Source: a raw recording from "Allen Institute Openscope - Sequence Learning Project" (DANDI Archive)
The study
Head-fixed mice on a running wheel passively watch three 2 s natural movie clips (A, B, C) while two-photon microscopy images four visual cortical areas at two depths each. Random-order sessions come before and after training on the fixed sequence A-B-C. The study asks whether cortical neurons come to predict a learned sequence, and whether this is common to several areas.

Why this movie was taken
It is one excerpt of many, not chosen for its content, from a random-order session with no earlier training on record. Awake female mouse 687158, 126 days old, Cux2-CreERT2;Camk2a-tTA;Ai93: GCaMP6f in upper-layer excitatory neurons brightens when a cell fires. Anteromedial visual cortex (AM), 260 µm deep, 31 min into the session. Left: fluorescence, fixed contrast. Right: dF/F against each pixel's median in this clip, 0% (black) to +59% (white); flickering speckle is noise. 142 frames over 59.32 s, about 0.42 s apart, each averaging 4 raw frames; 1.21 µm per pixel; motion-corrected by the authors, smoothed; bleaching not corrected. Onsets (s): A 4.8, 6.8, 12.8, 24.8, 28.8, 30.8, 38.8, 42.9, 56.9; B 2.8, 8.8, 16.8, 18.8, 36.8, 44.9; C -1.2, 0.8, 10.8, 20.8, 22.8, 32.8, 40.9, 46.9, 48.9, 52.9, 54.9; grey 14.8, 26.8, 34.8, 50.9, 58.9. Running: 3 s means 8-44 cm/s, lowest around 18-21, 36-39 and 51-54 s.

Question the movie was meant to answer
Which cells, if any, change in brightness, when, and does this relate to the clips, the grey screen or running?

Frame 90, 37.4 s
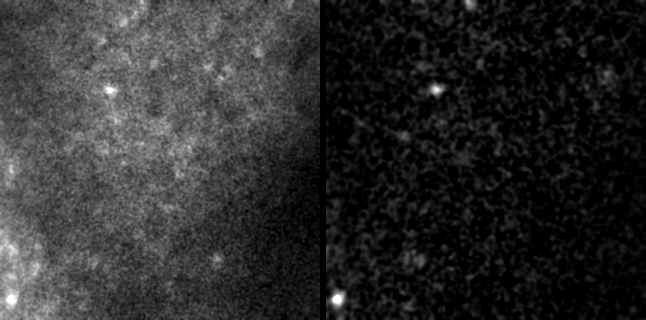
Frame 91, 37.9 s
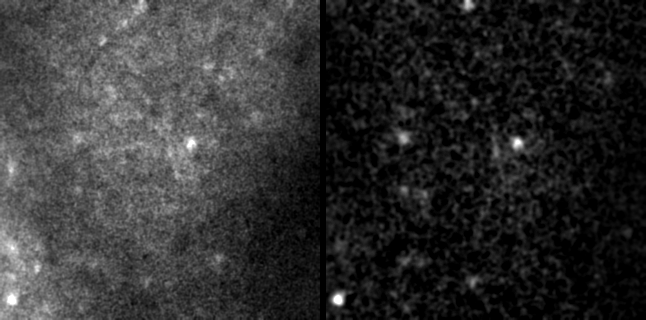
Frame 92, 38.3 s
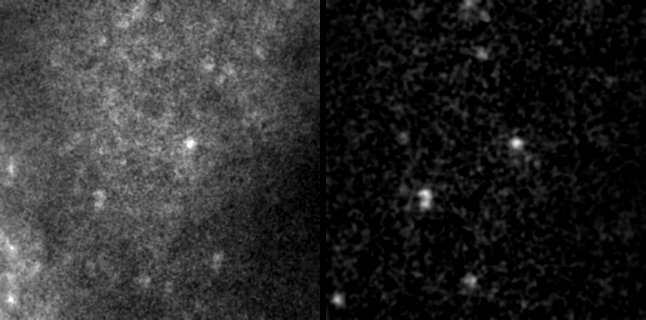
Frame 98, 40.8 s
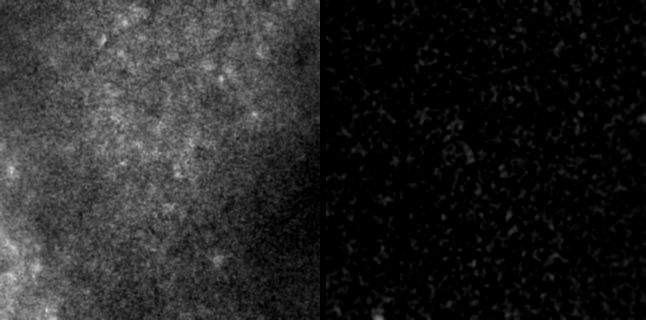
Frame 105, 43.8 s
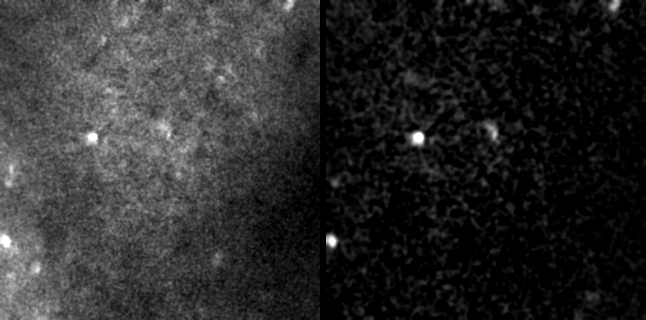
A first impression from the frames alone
A multi-cell ensemble seems to be re-formed 16 s later under a different clip. Frames: five sources raised at 37.4-38.7 s (B) are raised again in the same places at 53.4-54.3 s (C): upper-edge, side-edge, central, upper lobe and lower-edge. The notes counted fewer members. The upper-edge cell leads and the central cell follows both times, and most members are lit 1.1-1.5 s into the clip although the clips differ. The slow-running group at 20-22 s shares the upper-edge cell with this set and the patch cell only with the earlier bout, and its bright mid-field cell lies slightly off the central cell, so two slow bouts match far better than all three. Inference: a recurrent assembly may be released when the mouse slows, and its order may be internal instead of stimulus-driven. A depth shift could expose the same cells twice, but it would not easily make them peak in different frames.

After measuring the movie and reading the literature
Same five cells lit in two slow-running spells
In one minute of imaging from a running mouse's higher visual cortex, the same five spots, probably cells, lit up together in two slow-running spells 16 s apart under different film clips; what triggers them is untested.

What cannot be tested comes first. Whether slowing triggers this activity needs the other slow bouts of the session, full-rate wheel speed, and pupil, face and eye records; none is available. My strictest count of recurrence over three bouts came out at p 0.08-0.09, and the three testable other movies do not clearly repeat it.

What is seen is narrower. In one field of one mouse, five of five named sources rose together at 37.4-38.7 s and again at 53.4-54.7 s, in the same places, under clips B and C. All five were active in exactly two of 29 presentations, and none in 23. Both times fall in or just after the slowest 3 s bins.

The earlier slow bout at 19-22.5 s is only partly the same. The upper-edge cell takes part and the upper lobe weakly; the bright central source there is probably a neighbour. Over all detected sources the three best window pairs are the three slow-bout pairs, but after merging duplicates 12 of 77 sources recur in at least two bouts: p 0.016 against independent shifts, 0.077 when the windows are moved together, and only 2 of 77 in all three. The 37/54 s pair taken alone is just below a movie-wide limit. The upper-edge cell leads in each bout, but the group's order does not repeat.

Processing is unlikely to have made it. I measured the fluorescence panel after local background subtraction, so the dF/F display is not involved. Averaging four raw frames and smoothing can blur neighbours and hide order below 0.4 s, but cannot make discrete spots recur 16 s apart. The clip is a one-minute excerpt, so selecting one striking pair is a real risk. Lateral shift is under 0.4 px, and bouts show no move along a depth axis from a second movie of this field, which recovers synthetic mixes in both directions, though not a true shift. Borderline texture similarity between bouts remains.

The likeliest explanation, inferred and about 55%, is behavioural state: cells quiet in fast running become active when speed falls. Against it, several other recurring sources also fire outside slow bins, and some fast windows recur as strongly. A visual response gated by low speed is the main rival.

Running-suppressed cells are known in this area (PMC8967903), and recurring ensembles in visual cortex are known too (PMC8376248). What remains is a small example, worth checking in the whole session.

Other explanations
1. Visual response unlocked by low speed: about 18%. The central region peaks 1.1, 1.1 and 1.4 s after a clip onset (C, B, C; the first probably a neighbour); such a coincidence has p about 0.09-0.13. Not excluded.
2. Eye movement, grooming or facial movement accompanying slowing: about 10%; untested.
3. Chance plus selection from one minute: about 8%. The pair alone is just below a movie-wide limit and the five were picked after seeing them; but five separate cells with few events elsewhere argue against it.
4. Internally ordered assembly: about 5%. Order does not replicate; no perturbation.
5. Axial motion: about 4%. A same-mouse movie of the same field, nominally 16 um shallower and two days later (correlation 0.54 after a 6 px shift), defines a depth axis. Inactive pixels read -0.007, -0.002, -0.002 in the three bouts; synthetic mixes of -0.2, -0.1, 0.05, 0.1, 0.2 read -0.197, -0.098, 0.052, 0.102, 0.202. Largest single bout frame is 0.026, within the all-frame range -0.044 to 0.060. Limits: the control is an image mix, not a real shift, and a move deeper is tested only by extrapolation. Of the five, upper-edge (633), central (794) and upper lobe (756 raw units) exceed or approach the largest static contrast, 649; left (483) and lower (349) do not. Against exclusion: inactive-texture residuals between bouts are 0.062-0.068, above the null median 0.036 but below its 95th percentile 0.074; an earlier test with a wider mask gave 0.144 and 0.126 for two of three pairs against an upper limit 0.115.
6. Neuropil or neighbour bleed: whole-field brightness is highest in the movie at 37.9 s and explains weak values, but the five remain discrete foci after local background subtraction.

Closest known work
Nearest: PMC8967903 (opened). Allen two-photon data including Cux2 layer 2/3; many cells are negatively correlated with running, and in AM, PM and RL the mean correlation is negative during stimuli. Same: area, line, sign. Different: single-cell tuning and averages; the passages read do not report the same group returning in successive slow bouts.
PMC8376248 (opened): layer 2/3 ensembles in awake mouse visual cortex recur in spontaneous and evoked activity for weeks, with some cells negatively correlated with locomotion. Same: recurring co-active groups. Different: long recordings, functional-connectivity ensembles, not tied to slowing in the passages read.
Not opened, abstracts only: PMC7318612 (z-motion), PMC5289925 (stable locomotion modulation in V1).
Left as new: only a one-minute example of five AM cells co-active in two slow bouts under different clips.

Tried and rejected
Fixed firing order: not reproduced. One group in all three bouts: not significant in 3 of 6 versions with independent shifts and in 5 of 6 with joint shifts. Lateral motion and drift along the measured depth axis: no. Bout cells more active when the same mouse sat still two days later: 17% v 15% of other sources above z 8, random points 7%; mean active frames 1.33 v 0.54, not tested (other session and depth). First texture test left only 16% of the field and was replaced. Repeat in other movies: not clear.
Change from my first draft: its title said "whenever a mouse slows down" and it treated the earlier bout as equal; duplicate merging does not support that, so claim and probabilities are lowered.

